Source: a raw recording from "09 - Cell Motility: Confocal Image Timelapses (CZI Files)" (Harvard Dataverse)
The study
Live cells with a constitutive red fluorescent reporter were imaged hourly in hydrogels (3D culture inferred). Species, cell type and gel composition are not stated. Conditions are Control, Stiff and CondMed (inferred: untreated, stiffened gel, conditioned medium), each with three gels and three fields per gel, in four imaging sessions.

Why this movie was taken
It is one routine recording from a collection made to track cell motility: Control, gel 2, field 3. Left (grey): red reporter, maximum projection of 27 confocal planes (nominal step 5.67 µm). Right: the same signal in red over brightfield (grey, middle plane only), used by the authors to track gel drift. Both panels show one 639 µm field, 1.07 µm/pixel, 10x/0.30. Ten frames, 1 h apart, cover labelled hours 15-24; what hour 0 marks is unknown. Projection hides depth movement. Drift in xy and focus is uncorrected, so motion shared by the whole field is gel or stage drift, and cells can brighten or fade by entering or leaving the imaged depth. Objects without red may still carry the reporter. The brightest parts saturate. Large round brightfield outlines are unidentified.

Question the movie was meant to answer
Do the cells change position or shape over these hours, beyond any drift of the gel?

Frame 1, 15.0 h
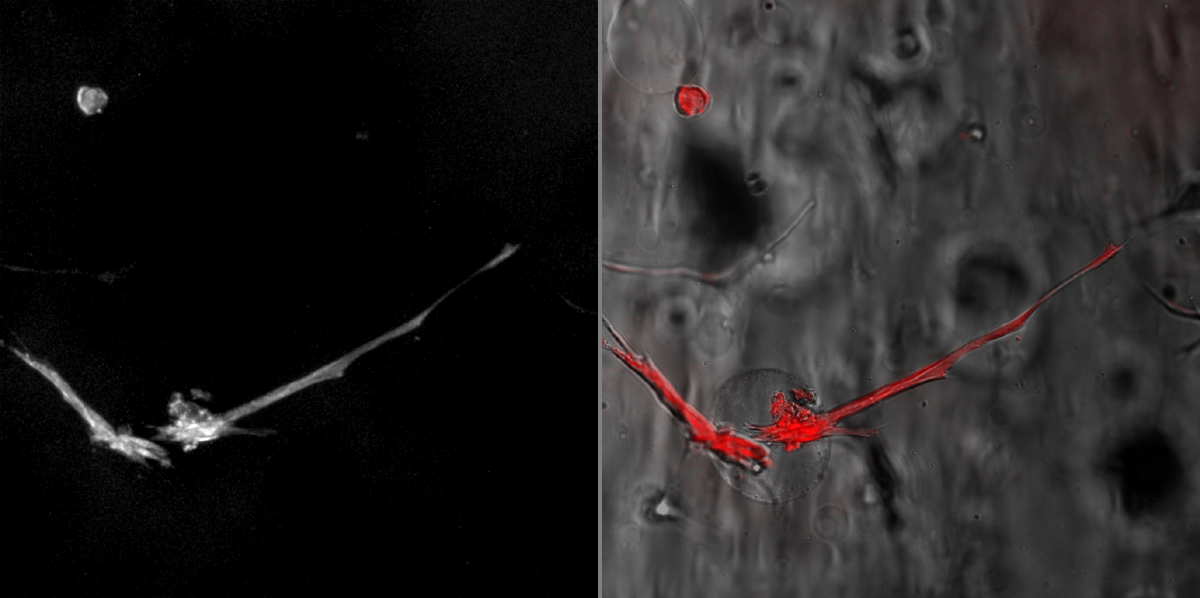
The system is a sparse population of living cells in a hydrogel, probably embedded in 3D. In other 3D cultures, mesenchymal-type cells move by pushing out actin-driven protrusions, gripping the matrix through integrins, and pulling the body forward with actomyosin. They need pores, compliance or local proteolysis to make room. The reporter fills the cells and outlines their shape, but does not report adhesion, force or matrix breakdown. Hourly imaging of this control gel tests whether cells migrate or remodel beyond any drift they all share.

At 15 h the cells are in contrasting states. Two are strongly polarized: their thick, bright ends lie close together over a large round outline of unknown identity, and each sends an arm away. The longer arm runs roughly 390 µm and flares at its tip, which suggests an anchored or exploring end, though one frame cannot say which, or whether more than one cell contributes. Its base bristles with short spikes and carries a lumpy, granular mass that could be ruffled or blebbing cell, or fragments of a dying one. Another cell, about 30 µm across, is round and without protrusions: unspread, confined, or pre-division. A slender process to the left is clear in brightfield but barely labelled, so weak-reporter or out-of-depth cells are probably present too.

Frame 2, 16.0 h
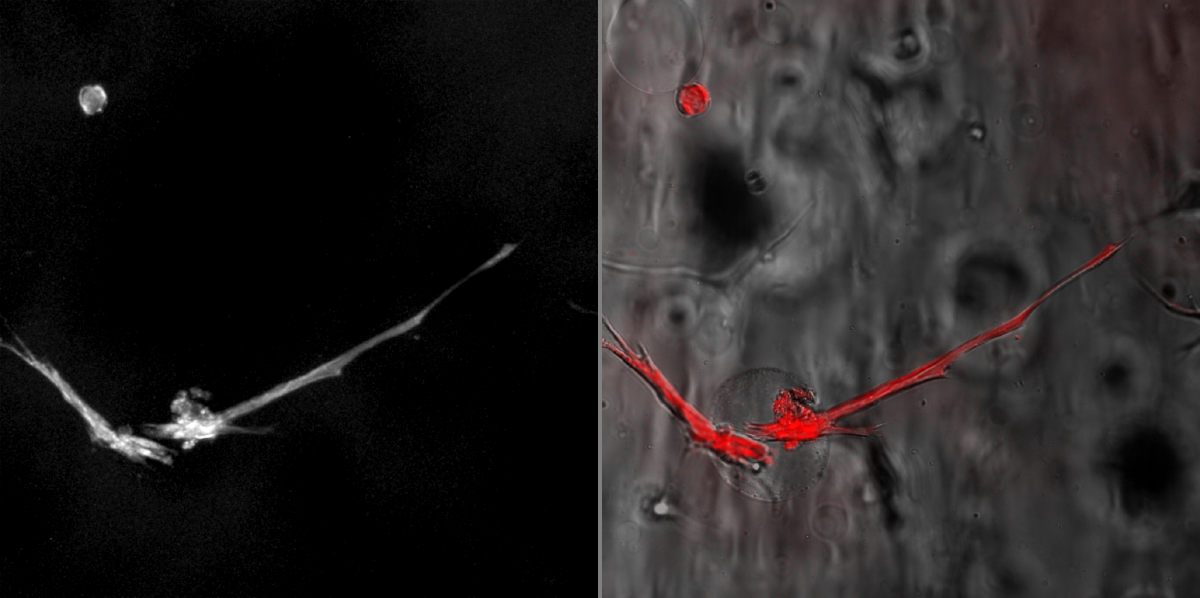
Over this hour the polarized cells hold their positions and overall shape, so neither body shows net migration. The long arm keeps its course and the reach of its tip almost unchanged, as expected if it is anchored or confined to a track in the gel. Its flared tip looks slightly narrower, which could be a small retraction of its spread edge or a change in focus. The facing ends keep their prongs and remain apart in projection. The granular mass keeps much the same lobes and its outlying piece, so there is no sign of rapid blebbing; slow ruffling or lingering cell debris remain possible.

The other arm's outer end now shows two clearer fine strands, while the weakly labelled process beyond it drops out of the reporter image but remains, blurred, in brightfield. A focus shift probably explains both better than new branching and loss of a process. The round cell stays round, with no sign of spreading or division.

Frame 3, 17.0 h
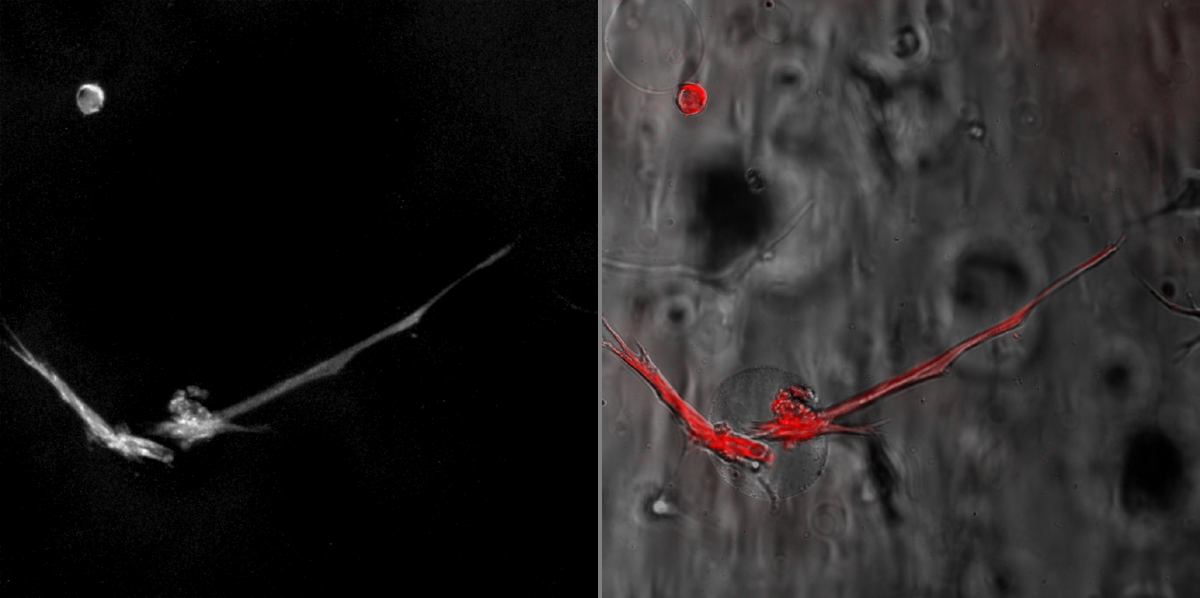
The polarized cells hold their ground for a second hour: their facing ends stay apart, the long arm keeps its course and web-like shoulder, and its tip reaches almost the same point. Such persistence suggests that adhesion to the gel, or confinement by it, balances contractile pull, although the reporter measures neither. The long-armed cell dims along its shaft and base while its neighbour dims less and the round cell brightens at its rim. With the shape kept, a change in the imaged depth explains this better than reporter loss or cell damage; it could also make the arm's tip look finer.

The granular mass retains its main lobes and outlying piece, which further weakens the case for active blebbing. The round cell now has a brighter rim around a darker interior, possibly a nucleus or vacuole excluding reporter, or a focus effect. It neither spreads nor divides, and its shift of a few micrometres is too small to count as migration.

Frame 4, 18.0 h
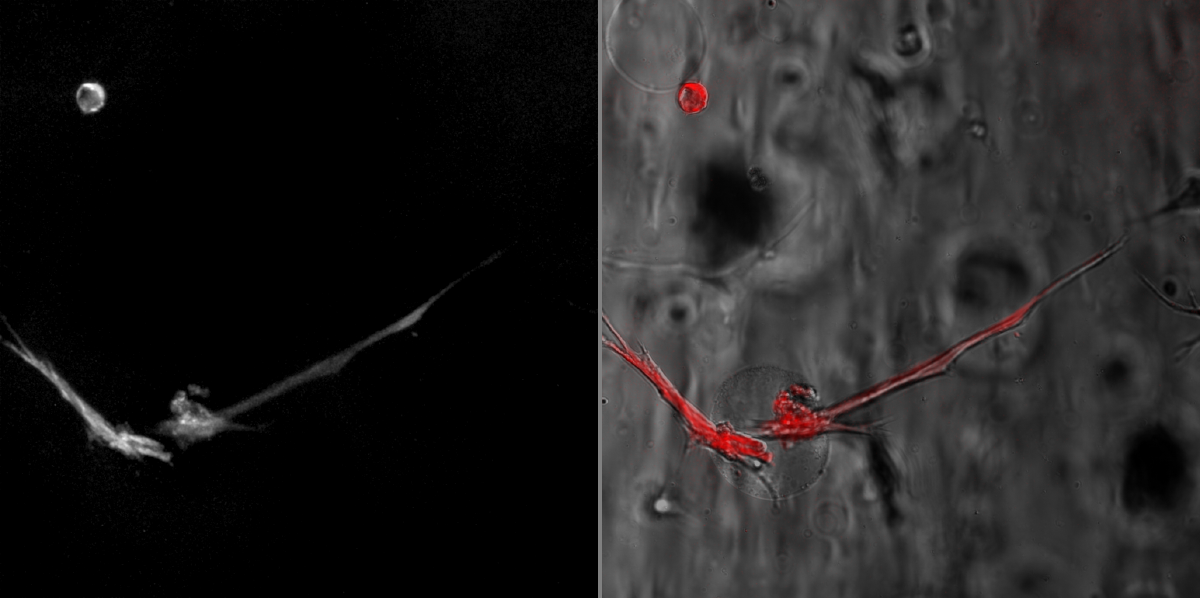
The polarized cells stay anchored for a third hour, and again neither body moves. The long arm's reporter now fades out short of its earlier end, but brightfield still shows the arm reaching almost the same point, so this is not retraction. The long-armed cell dims while its neighbour and the round cell stay bright. That selectivity argues against bleaching common to all cells and further supports this cell slipping toward the edge of the imaged depth.

The one hint of local remodelling is in the neighbour's facing end. Its two prongs looked nearly joined at the tip and now form an open fork, with the upper prong slightly shorter. A protrusion edge pulling back by a few micrometres could do this, but so could a focus change. The granular mass keeps its lobes, and its outlying piece looks more clearly separate without moving away. The round cell remains unspread and undivided; its slight shift resembles that of nearby gel features, so it is probably drift.

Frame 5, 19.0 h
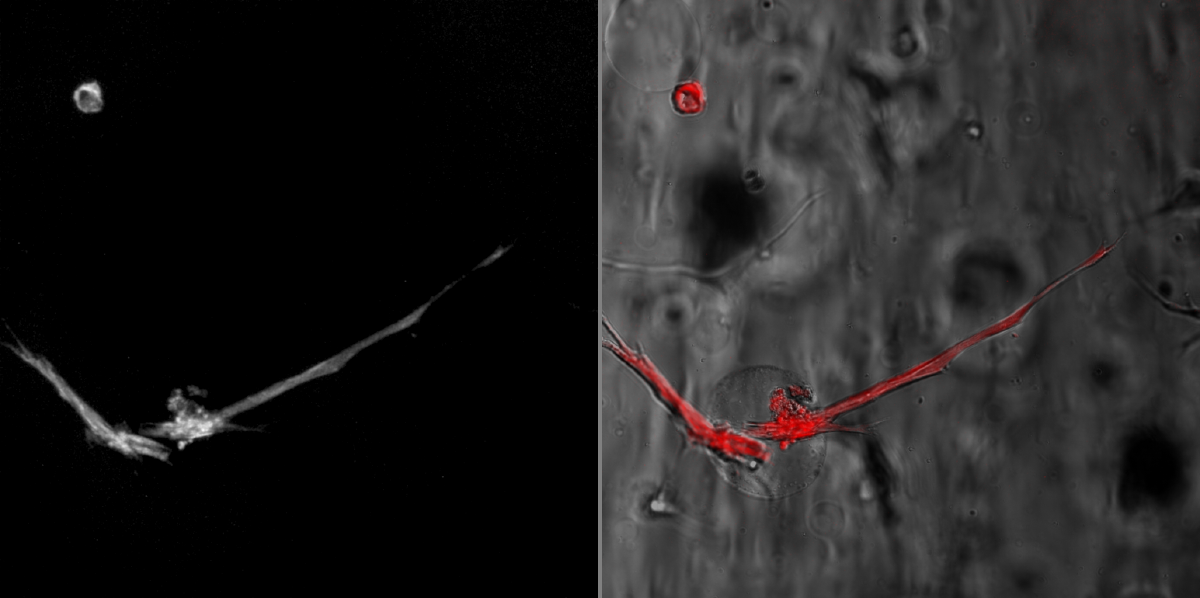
The slender process above the pair gives the first plausible sign of growth: beyond the bend where it ended in earlier hours it now carries a fine outermost segment, roughly 20 µm long. Its shaft was just as sharp at 15 h, when it stopped at the bend, so focus alone explains the change poorly and the tip has probably pushed into the gel. It was blurred at 17 and 18 h, so the hour of growth is uncertain, and a tilt into the brightfield plane remains possible. This process carried faint reporter at 15 h, so it belongs to a labelled cell that is now too dim or too deep to show.

The long-armed cell is still anchored. Its reporter again fills the shaft along the same course, which argues against lasting reporter loss or damage. Its swollen, slightly flared end sits roughly 8 µm short of its 16 h position, with a fine thread running on, which could be an early withdrawal of its tip.

The neighbour's prongs again look nearly joined, so the open fork at 18 h was probably a focus effect. The granular mass keeps its main lobes and curved outlying piece. The round cell becomes slightly angular on one side but neither spreads nor divides.

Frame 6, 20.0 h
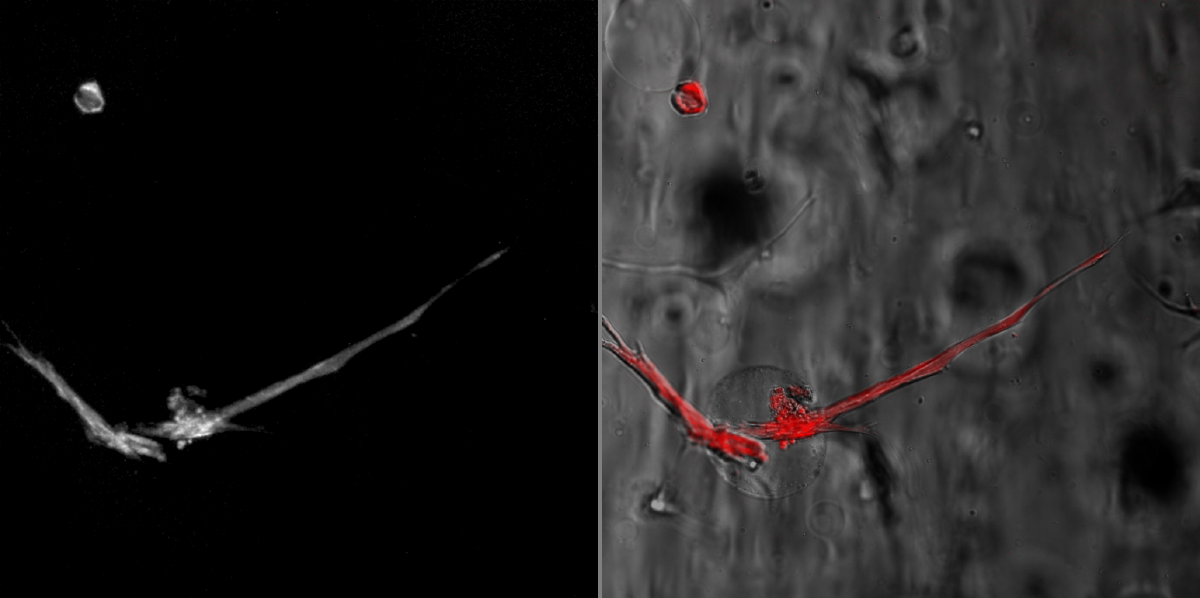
The slender process above the pair probably withdraws its newly seen tip. Its bent outermost segment, roughly 20 µm long, is no longer visible, and it again ends near the bend, with a hint of a fork. Its shaft and the bright speck beside it have not shifted, and the field has barely drifted or changed focus over this hour, so neither shared motion nor a general focus shift explains the loss. The tip probably lost grip and was pulled back while the shaft stayed held. It could also have tilted out of the brightfield plane alone, and its faint reporter, last seen at 15 h, is not there to follow it through depth.

The polarized cells remain anchored. The long arm keeps its course, but its swollen end has lost its flare and lies roughly 14 µm short of where it was at 16 h, with only a fine thread beyond. A gradual withdrawal of the tip now looks more likely than focus alone. The granular mass keeps its lobes and curved outlying piece. The round cell stays angular, with a darker interior than at 15 h; it extends no protrusion and does not divide.

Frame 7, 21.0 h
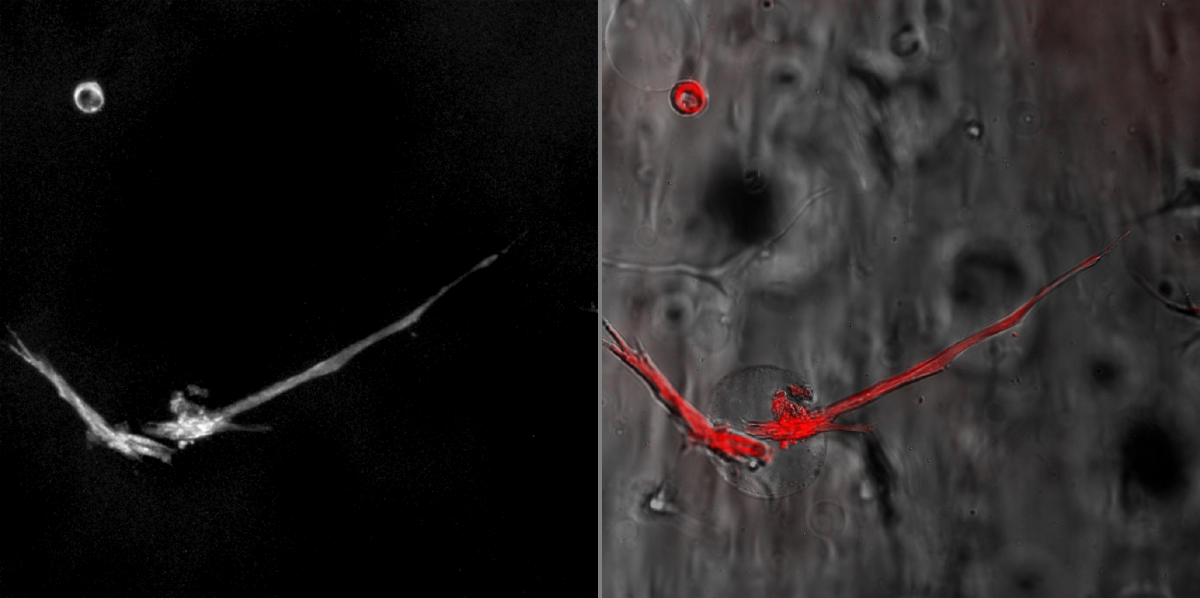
The long-armed cell is drawing in the end of its arm while its body and shaft stay anchored. The swollen end now lies roughly 20 µm short of its 16 h position, and brightfield shows the arm thinning there too. A faint reporter-bearing filament runs about 40 µm on along the old path. In other cells, retracting protrusions leave such retraction fibres behind [PMC11081009], so this is probably one: membrane still gripping the gel after the cytoplasm has withdrawn. Brightfield already showed a thread ahead of the flare at 15 h, so part of the filament is older, and a brighter background now makes it easier to see.

The process above the pair has regained its bent outermost segment. With the 20 h loss occurring at unchanged focus, retraction and regrowth of an exploring tip is the likelier reading, though tilt is not excluded. At the far edge beyond the arm, the curved process has lost the faint reporter it carried at 15 and 16 h, while a new bright patch sits where it leaves the field; its shape in brightfield is unchanged, so a depth change is likely.

The round cell is smooth again, and its bright rim around a dark interior is much stronger than at 17 h. It neither spreads nor divides, and the granular mass keeps its main lobes.

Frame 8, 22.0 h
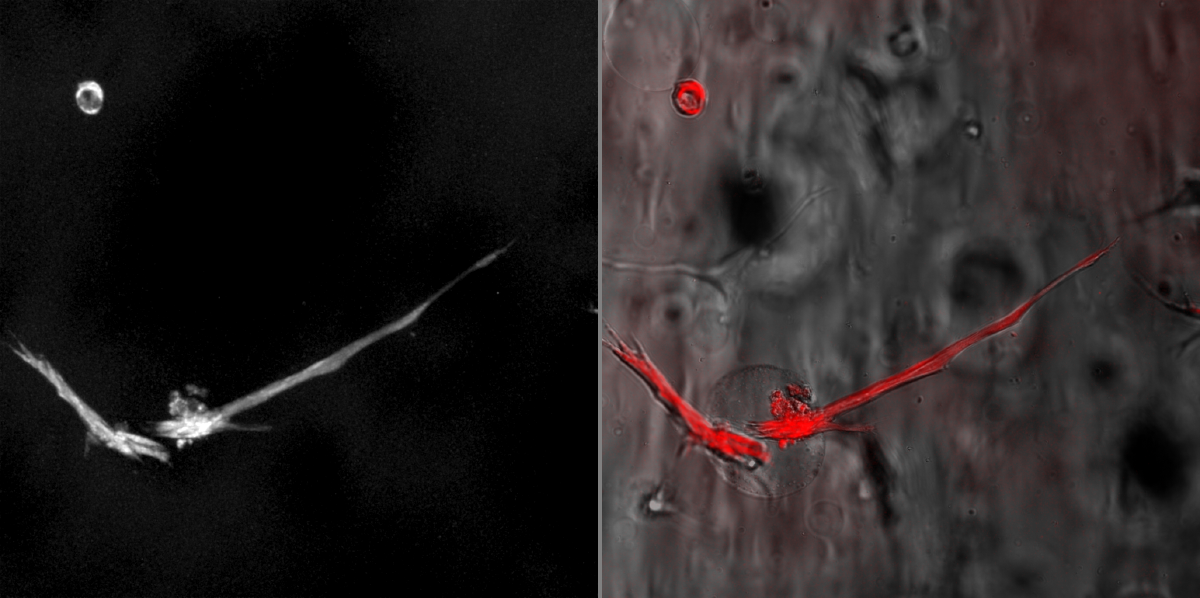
The neighbour now begins to draw in one of its fine extensions. At its outer end, the upper strand of the fork was a smooth, solid process at 21 h; it now tapers to a thin, uneven thread in both the reporter and brightfield, its thick part shorter by about 10 µm. As the reporter is brighter overall this hour, fading cannot explain this. The strand probably withdraws its cytoplasm toward the cell while its membrane stays stuck to the gel, leaving a thread like the one at the long arm's tip.

The bodies of both polarized cells stay anchored. The long arm's thick end pauses near its 21 h position, while the thread beyond it can be followed about 13 µm less far, through either loss of grip or loss from the imaged depth. The neighbour also shows a thin side spike more clearly, near its facing end. This could be a small new protrusion, but focus could also sharpen an existing one.

The granular mass keeps its lobes and detached piece in place, which still fits debris or slow ruffling. The round cell's ring is more uneven and slightly oval, without spreading or division, and the process above the pair keeps its bent end.

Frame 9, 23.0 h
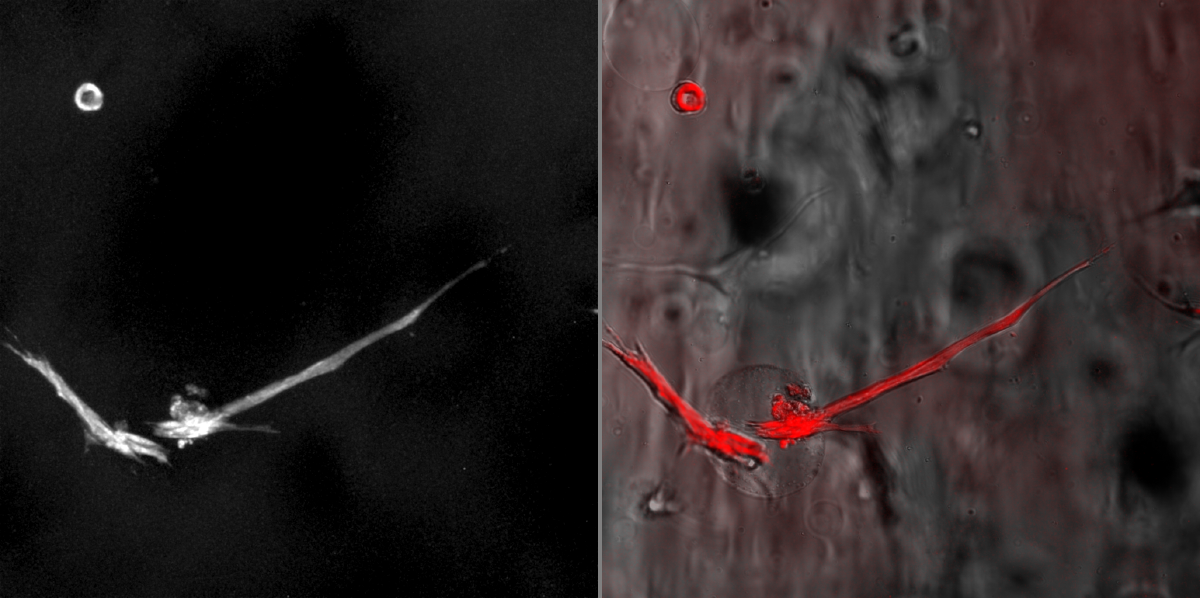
The long-armed cell resumes pulling in its tip. The thick end of the arm retreats a further 15 µm or so, in brightfield as well as in the reporter, although cells and background brighten. It leaves a fine thread on the old path with a small bead of reporter stranded on it. This fits actomyosin drawing cytoplasm back while the membrane thread keeps its grip, though the reporter shows neither motor nor adhesion. The shaft, shoulder and body have not followed, so the cell shortens its exploring end without moving.

The neighbour does the same at its outer fork, where the upper strand is now mostly a beaded thread with a short stub at its base. Near its facing end, by contrast, its side spike reaches further out, which supports a real, slowly probing protrusion. Cells here can evidently retract some extensions while pushing out others.

The round cell's outline is again a smooth circle. Its rim is now thick and bright around a dark centre, a lasting change from the filled disc of 15 h, even though its shape has only fluctuated. It shows no spreading or division. The process above the pair keeps its bent end, and the granular mass keeps its lobes and outlying piece.

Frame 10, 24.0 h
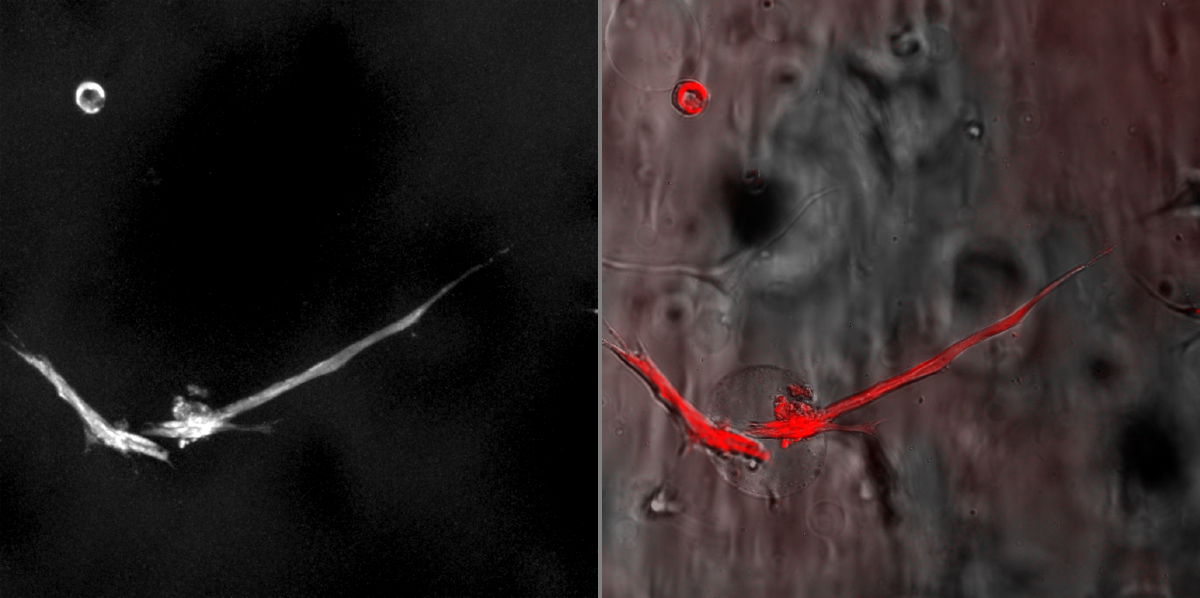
Both polarized cells hold their bodies in place while remodelling their extensions. The long arm's swollen tip is now gone: the last thick stretch has thinned and beads of reporter lie along the thread ahead of it. In brightfield the thick arm ends about 40-50 µm short of its 16 h position, though the thread keeps nearly its 23 h reach. The tip's cytoplasm has evidently withdrawn, leaving a probable retraction fibre. The neighbour's upper outer strand is likewise reduced to a beaded thread parted from the shaft in the reporter.

Elsewhere the gel is still being probed. The long-armed cell's end toward the neighbour narrows to a point reaching roughly 15 µm further than at 23 h, beside a small hooked strand. It reached as far at 19 and 20 h, so this looks like re-extension. The small fork on its opposite side process also resembles one hinted at before. The neighbour's side spike has vanished, and the upper prong of its facing end is shorter while a fine filament at its tip is longer.

The granular mass and the process above the pair hold their places; the round cell remains ring-like, unspread and undivided. Across nine hours the labelled bodies stay within about 2 µm of the drifting gel. The reporter cannot show whether adhesion or confinement holds them.

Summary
A few living cells sit in a control hydrogel, probably in 3D. In other 3D cultures, such cells move by extending actin-driven protrusions, gripping the matrix and pulling the body forward. Here, two polarized cells hold their bodies in place from 15 to 24 h, their thick ends facing each other and an arm running away from each. Adhesion or gel confinement probably holds them; the reporter measures neither.

Their extensions do change. The long arm's flared, swollen end withdraws from about 19 h, and its thick part ends some 40-50 µm nearer the body at 24 h than at 16 h. A fine, beaded thread remains on the old path. From 22 h the neighbour's outer fork loses the thickness of one strand in the same way. In other cells, withdrawn protrusions leave retraction fibres [PMC11081009], which these threads resemble. The round cell never spreads or divides, though its reporter becomes ring-like. The granular mass keeps its main lobes, fitting debris or slow ruffling better than vigorous blebbing.

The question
For position, the answer is clear in xy: the labelled bodies stay within about 2 µm of the gel after shared drift, as comparing 15, 20 and 24 h shows. Two other control fields, from gel 3, are similarly still. Movement in depth cannot be judged from the projection.

For shape, the answer is yes at the extensions. The best evidence is the long arm's tip, which thins in both reporter and brightfield while reporter elsewhere brightens, so neither fading nor drift explains it. Focus varies, especially at 17-18 h, so hourly rates are rough. Few cells are visible, so this field cannot represent the control condition.

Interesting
1. The long arm and the neighbour's outer fork both withdraw their thick ends yet leave threads behind. The cells may be shortening exploring ends while their bodies stay anchored. Confidence is moderate to high for withdrawal, low for its cause. Imaging every few minutes with actin and membrane reporters and embedded beads would show grip and pull.

2. The round cell changes from a filled disc at 15 h to a bright ring around a dark interior from 21 h. A vacuole or reporter-excluding nucleus could do this, as could a stressed or dying cell. The trend is clear, its cause is not. Single-plane stacks with nuclear, membrane and viability dyes would test it.

3. The process above the pair gains a bent tip, roughly 20 µm long, by 19 h, lacks it at 20 h and has it again from 21 h. It carried faint reporter at 15 h, so it is part of a cell. Probing, with growth, retraction and regrowth, is likely because focus was unchanged from 19 to 20 h; local tilt is possible. Confidence is moderate. Brightfield stacks or a membrane dye would separate these.

